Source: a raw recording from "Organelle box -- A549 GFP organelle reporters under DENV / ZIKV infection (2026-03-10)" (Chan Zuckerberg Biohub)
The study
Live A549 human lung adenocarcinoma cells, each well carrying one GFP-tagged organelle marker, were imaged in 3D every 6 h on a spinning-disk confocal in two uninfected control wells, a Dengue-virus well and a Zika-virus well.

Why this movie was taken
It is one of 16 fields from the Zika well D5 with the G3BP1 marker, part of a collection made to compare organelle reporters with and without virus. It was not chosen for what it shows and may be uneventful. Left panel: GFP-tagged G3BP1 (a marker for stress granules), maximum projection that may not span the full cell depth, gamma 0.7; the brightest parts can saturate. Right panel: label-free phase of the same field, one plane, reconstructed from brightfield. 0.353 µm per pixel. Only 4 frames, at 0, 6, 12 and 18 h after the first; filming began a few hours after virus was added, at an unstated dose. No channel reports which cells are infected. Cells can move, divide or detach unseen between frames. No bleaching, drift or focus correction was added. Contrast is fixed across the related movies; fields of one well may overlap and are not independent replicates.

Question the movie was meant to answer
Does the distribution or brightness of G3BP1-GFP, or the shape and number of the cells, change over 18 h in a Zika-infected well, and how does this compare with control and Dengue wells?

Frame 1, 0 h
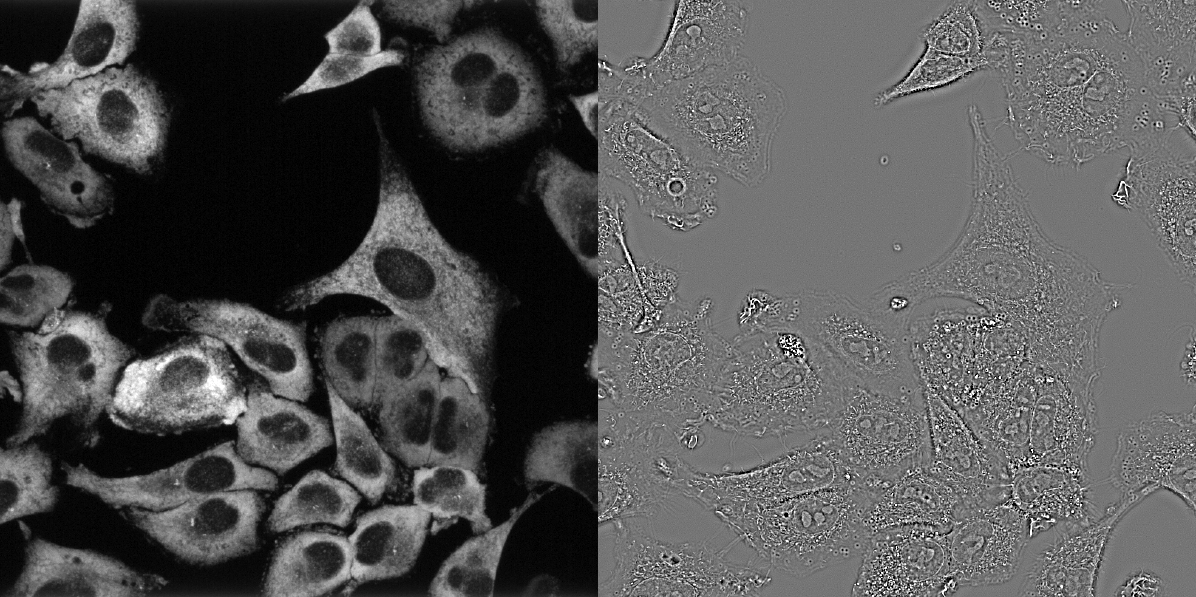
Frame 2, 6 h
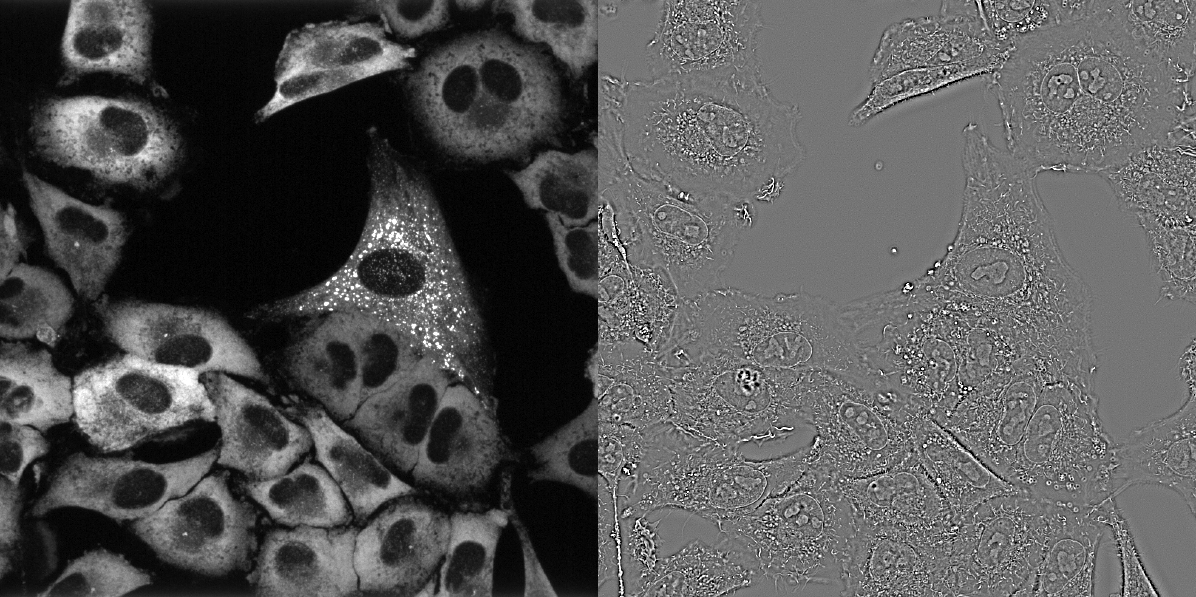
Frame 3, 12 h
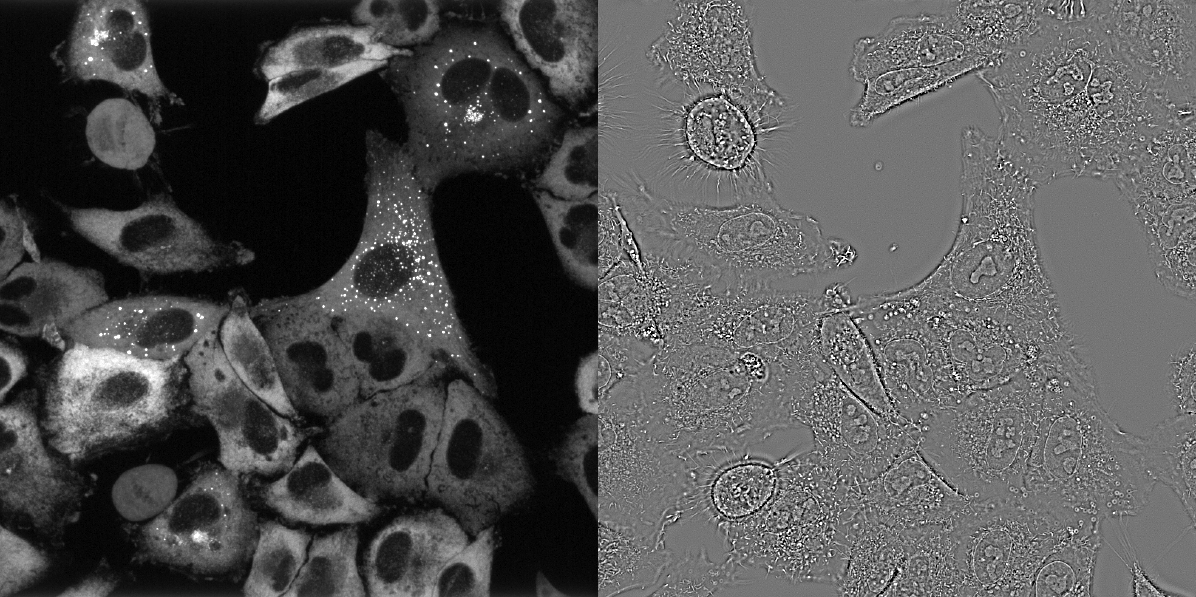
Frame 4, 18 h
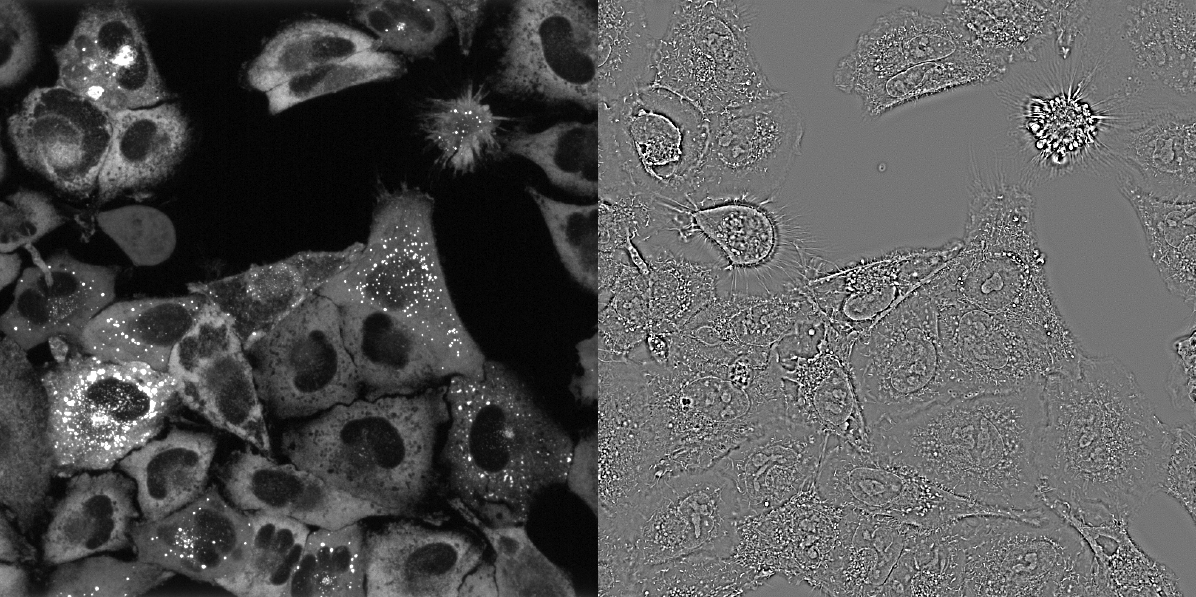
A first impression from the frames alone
The upper-left vacuolated cell may be one daughter of the cell in mitosis 6 h earlier. At 12 h a rounded cell with a dark central band and retraction fibres sits here. At 18 h two touching cells flank its former position: one looks ordinary with an indented nucleus, and the other holds a compact body inside a wide G3BP1-poor space. If they are sisters, the vacuolation arose within 6 h of division and in only one daughter. That would be an unexpected asymmetry for a virus inherited by both. It also reopens the cell-in-cell reading, because entosis is known to be promoted by mitotic rounding. Alternatives are that the vacuolated cell moved in, or that division and vacuolation are unrelated.

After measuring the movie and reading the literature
Zika-field cell vacuolates, perhaps just after dividing
In a Zika-treated well, one dividing lung cell was possibly replaced within six hours by one ordinary cell and one whose nucleus is ringed by a huge vacuole, but two other cells in the well formed the same ring without any visible division, so division is not required for it.

Three tests the claim needs cannot be run here: continuous tracking, counting nuclei in the vacuolated cell, and identifying infected cells. The sister link is therefore unproven.

The first reader saw a dividing cell at 12 h and, six hours later, an ordinary cell beside one holding a compact body in a large clear space. The images hold up. The 12 h cell is rounded, lacks a nuclear outline, carries retraction fibres and has a near-vertical G3BP1-poor band about 10 µm long. The 18 h pair is unsaturated, and the ring and body appear in both the projected GFP and single-plane phase, so projection alone did not make them.

Sisterhood is about 0.6 likely. The plate predicts daughters left and right and their areas are compatible with one parent (1192 against 1060 µm²). But the ordinary cell occupies the mitotic site while the vacuolated one lies 23 µm left, summed GFP does not balance, and another rounded cell lay just beyond the left edge at 12 h.

Division is not required for the vacuole. Two of two cells that could be followed cleanly formed it with no visible division: in field 1 a ring appears around the same indented nucleus and organelle patch; in field 12 lacunae at 12 h become a ring around a nucleus with matching nucleoli. A third candidate is ambiguous and not counted. These cells also explain the compact body as the cell's own nucleus and organelles, making cell-in-cell unlikely, though not excluded.

Evidence the other way: in field 1 one spread cell at 12 h is replaced by two small touching cells at 18 h, both vacuolated. If these are daughters, vacuolation can follow division there, and in both. Whether division makes vacuolation more frequent is untested; two tracked cells cannot say. That possible pair also argues against a general sister asymmetry.

By eye, the two control fields showed no rings, but an automatic screen could not separate conditions, all Zika fields are one well, and Dengue was not examined. That the virus causes the vacuoles here is inferred.

If the main pair are sisters, a difference in timing is enough: vacuolation is patchy and can appear within one interval. The other 12 h division here gave two unvacuolated daughters.

Zika-induced, ER-derived vacuolation is established (review PMC6971992); the primary paper was unavailable. Mitotic entosis is known without virus. The record says nothing on either. What is left as new is one unproven pair with different fates. A five-minute time lapse with nuclear and membrane markers would settle it.

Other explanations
1) Cell-in-cell (mitotic entosis), about 0.08. For: a compact body in a clear space, recent mitosis nearby. Against: no host nucleus visible in the rim; the same body forms around a cell's own nucleus in 2 tracked cells. Not excluded without nuclear count.
2) Incomer from the left edge, about 0.35. For: rounded cell out of view at 12 h, asymmetric positions. Against: plate orientation, areas; the second daughter would have to be elsewhere.
3) Sisters differing only in timing: the likely reading if they are sisters. Vacuolation is patchy and can appear within one 6 h interval, so one snapshot will catch discordant pairs. The other 12 h division in this movie gives two unvacuolated daughters.
4) Division promotes vacuolation, about 0.12. For: this possible pair and the possible both-vacuolated pair in field 1. Against: 2 of 2 cleanly tracked cells had no visible division. Rates were not measured.
5) Artefact, under 0.03. The maximum projection could superimpose a neighbour over a cell and hide a nucleus in the rim, but the single-plane phase image shows the same ring and body; no saturation. The 6 h sampling, not projection, is what could create a false sister pair.

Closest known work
Nearest opened: PMC6971992 (passages), a review describing ZIKV-induced ER-derived vacuoles and paraptosis-like death, citing Monel et al. 2017. Same: massive cytoplasmic vacuolation. Differs: no sister-cell analysis in the passages read.
PMC9555206 (passages opened): 217 of 247 ZIKV-infected neural progenitors (88%) vacuole-positive, 52 of 229 with heparin. Same phenomenon, other cells, no lineage.
PMC5505699 (passages opened): mitosis drives entosis, one or both daughters entering neighbours or each other, in Cdc42-depleted 16HBE and in MCF7 and HCT116. Same: mitosis then a body in a clear space. Differs: two cells, no virus.
PMC5470047 (Monel et al., EMBO J 2017; attempted, not available): known only through citing papers; HeLa, fibroblasts, astrocytes.
PMC5826272 (abstract only): extreme cell-to-cell heterogeneity in dengue and Zika virus abundance; not sisters.
PMC5180086 (abstract only): ZIKV causes mitosis abnormalities and death in neural progenitors.
Left as new: only one unproven pair with different fates.

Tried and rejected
Automatic G3BP1-poor-area screen over six movies: it picked up nuclei and gaps, and one control scored as high as Zika fields, so it neither supports nor refutes the by-eye difference from controls. Nuclear-area comparison of parent and daughters: thresholds leaked or failed. Radial profiles: off target in one field; replaced by line profiles. Integrated GFP as a lineage test: did not balance, inconclusive. Field 12 bottom cell as a third undivided case: dropped as ambiguous. Left-edge inspection: could not exclude an incomer. Searches for discordant sisters: nothing matching.

